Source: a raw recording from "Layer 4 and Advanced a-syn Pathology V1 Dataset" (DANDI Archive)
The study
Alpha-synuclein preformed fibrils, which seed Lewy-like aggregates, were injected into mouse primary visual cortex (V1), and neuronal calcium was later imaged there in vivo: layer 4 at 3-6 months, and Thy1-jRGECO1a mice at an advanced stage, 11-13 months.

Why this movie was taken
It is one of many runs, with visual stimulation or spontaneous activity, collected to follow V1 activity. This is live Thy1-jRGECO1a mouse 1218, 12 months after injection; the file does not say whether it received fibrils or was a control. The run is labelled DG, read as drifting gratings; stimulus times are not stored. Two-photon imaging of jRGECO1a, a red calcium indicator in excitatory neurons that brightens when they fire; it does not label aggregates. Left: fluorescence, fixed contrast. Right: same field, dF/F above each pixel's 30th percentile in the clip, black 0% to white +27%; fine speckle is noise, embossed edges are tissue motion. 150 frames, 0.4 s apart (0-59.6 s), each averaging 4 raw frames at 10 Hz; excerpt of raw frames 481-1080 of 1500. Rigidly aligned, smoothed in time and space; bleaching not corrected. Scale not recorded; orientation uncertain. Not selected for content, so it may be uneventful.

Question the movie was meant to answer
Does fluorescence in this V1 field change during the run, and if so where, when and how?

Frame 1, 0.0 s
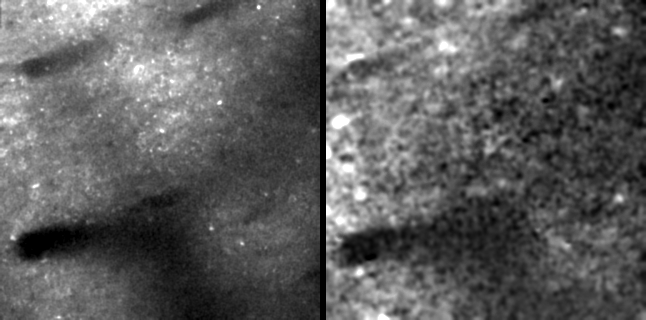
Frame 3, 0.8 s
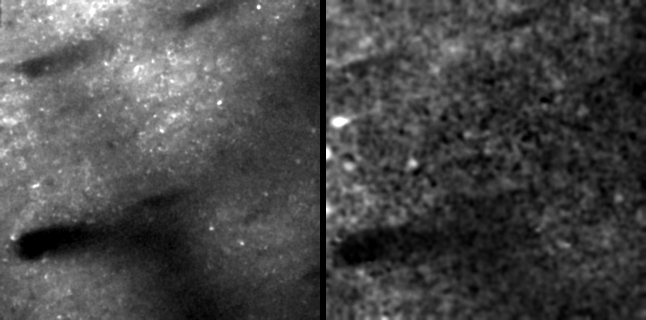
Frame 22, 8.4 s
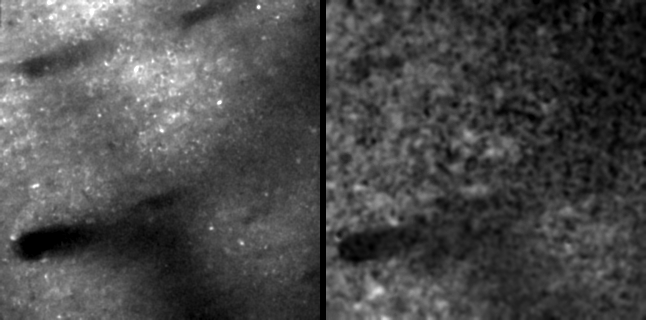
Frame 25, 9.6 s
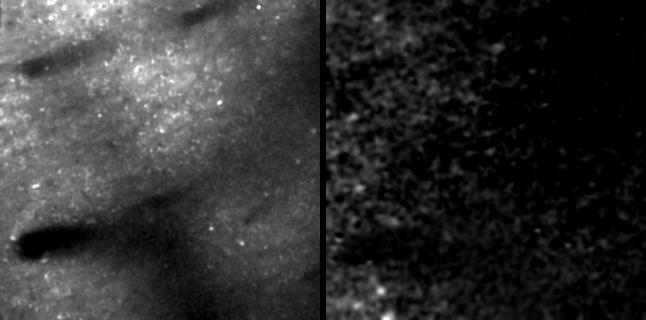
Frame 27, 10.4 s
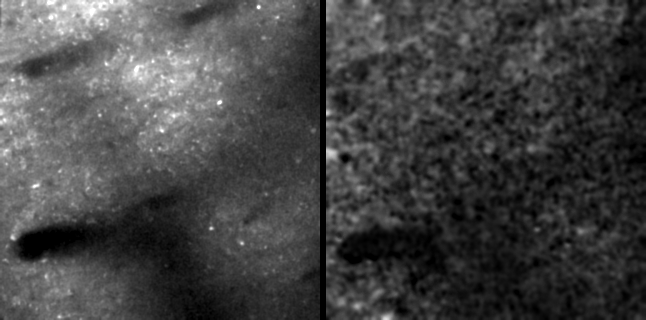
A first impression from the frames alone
A repeatedly bursting soma begins as a dark spot, below its own baseline, for about the first 12 s. In the close-ups, the place where the left-edge soma later bursts (16.4-16.8, 20.4, 32.8, 37.2, 52.8, 56.4 s) is a compact dark spot at 0.0-1.6, 3.2, 6.8, 9.6, 10.4 and 11.6 s. The neuropil around it is often well above baseline then. Note 4 called it a silent soma at one moment, but the persistence and later switch were not linked. Bleaching would make early frames brighter, so it predicts the opposite. Inference: either the cell had a lower resting calcium and joined the rhythm only after about 16 s, or slow drift or axial shift brought the soma into the plane. The bright partner just below it at 0-1.6 s supports displacement at the very start, but no such partner is obvious at 3.2-9.6 s. The sources near it at 10.4-11.6 s lie to its left, further away.

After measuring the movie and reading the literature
Early dark spot is an already active neuron
One neuron that later flashes strongly looks like a dark hole for about 12 seconds because its signal is modestly lower relative to tissue that is still bright, but it already shows weak pulses in step with its later 4-second rhythm; why its signal is lower at first is not settled.

What is untested comes first: the cause of this cell's lower early level. The file has no z-stack, stimulus times or behaviour, and the one focus test I could add was ambiguous.

The dark spot is real, and it is the same cell that later bursts. Its signal relative to its surroundings is 12% lower early than late, while all 13 static puncta measured stay within 4%. Between bursts it sinks lower in 3 of 3 early cycles than in any of 11 later ones.

The hole, however, looks deeper and more confined to the start than it is. The tissue around the cell starts about 7% brighter, so a dim cell stands out; bleaching therefore does not predict the opposite. The soma alone is not below its reference on average (+1.6%), although with the usual neuropil subtraction it is in 23 of 30 early frames, which favours the first reader. In 8 later frames the cell is again more than 5% below its surround, but the display has reached or nearly reached black there. The reference itself, a 30th percentile, is raised in a cell that is active for most of the clip; lowering it shrinks the effect without abolishing the asymmetry.

The cell was not silent. Brightenings centred on it occur in 4 of 4 early 4-s cycles. They match the late rhythm at the best of ten possible phases, and none of 2000 random places matched both amplitude and phase. Only about 3.6 cycles are available, phase agreement alone has about a 5% chance, and the early pulses do not follow the field-wide signal. That the rhythm is a grating cycle is inferred; only 1 of 4 other DG runs has a global peak at 0.25 Hz.

Early pulses are not demonstrably weaker (p=0.23), so the supported change is in level, not response size. Less firing between bursts is my preferred cause, at about 60%. A slight focal drift is the main rival, at about 30%. Regressing out puncta changes removes over half of the gap with two or three components, but almost nothing with one; it also removes 14-26% of a synthetic true step, and a late-only fit predicts none of it. Lateral drift of half a pixel does not explain it.

Averaging and excerpting cannot create this slow difference, but 0 s is not the run's start. The cell was not found in other movies. That apparent negative signals depend on baseline is in print, PMC7815594; this adds one example. Fibril status is unknown and nothing here bears on disease.

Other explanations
(a) Slow axial or focus drift as main cause of the lower early level: about 30%, raised on rechecking. For: full-clip regression on 2-3 components of 11-12 static puncta removes 53-64% of the early gap (-0.118 to -0.043/-0.055); static-pattern axis falls 1.15 to 0.98 near 16 s; soma correlates with a similar axis, r=-0.65. Against: the same regression also eats 14-26% of a synthetic genuine step; with one component nearly the whole gap remains (-0.099/-0.120); a fit on frames 39-150 only does not predict it (-0.010 to +0.032 predicted, -0.150 seen); puncta stay within 4%. The blur test did not discriminate (0.258 with 1-px blur against 0.263 without).
(b) Lateral displacement alone: about 3%. Drift is about 0.5 px (tracker recovered a synthetic shift); the gap survives registration; motion-predicted ratio is flat at 1.107-1.117. The bright partner is a separate punctum about 8 px below.
(c) Silent until 16 s: about 3%.
(d) Altered resting calcium or active suppression: about 7%; not measurable without calibration.
(e) Noise: rejected (about 10 field SD).
(f) Processing: the percentile reference, 0% clip and surround bleaching make the hole look deeper and restricted to the start, but cannot alone make the surround-relative difference (bursts and floors differ in the left panel too).

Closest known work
Nearest: PMC7815594 (opened). Same: calcium traces fall below F0 when a cell is usually active, and the baseline method distorts dF/F. Differs: zebrafish and simulations, true inhibition. What is left as new: only one more example, one mouse V1 cell, cause unsettled.
PMC8032960 (opened by keyword): F0 method, including sliding 8th percentile, changes event interpretation. Differs: rats, event counts.
PMC7318612 (opened): axial shifts of microns change two-photon intensity; the axial rival. Differs: synapses, reference volume.
PMC6181368 (opened): Thy1-jRGECO1a V1 grating responses, neuropil factor 0.7, prestimulus baseline. Differs: no within-run change in the passages read.
PMC8643497 (opened by keyword): cortical activity after striatal fibril seeding. Differs: site, group statistics.

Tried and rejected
Joining the rhythm only after 16 s: rejected. Lateral misregistration: rejected.
Own claims dropped or narrowed on rechecking: weaker early responses (p=0.23); other cells also quieter early (local-ratio transients above 0.15 at 1, 5, 6, 4 of 265 blobs in four windows, above 0.1 at 5, 13, 11, 12, but median variance unchanged; the ten cells of a check were chosen by largest transient, so biased); baseline percentile as the whole explanation.
Focus: 1-px blur control not discriminating; puncta regression ambiguous. Field matching to the other run: inconsistent patches.
Raw-data limits: 600 of 1500 raw frames, so 0-12 s is an excerpt and not the run's start; 4-frame averaging and 1-2-1 smoothing blunt events but cannot create the slow difference; 8-bit images.

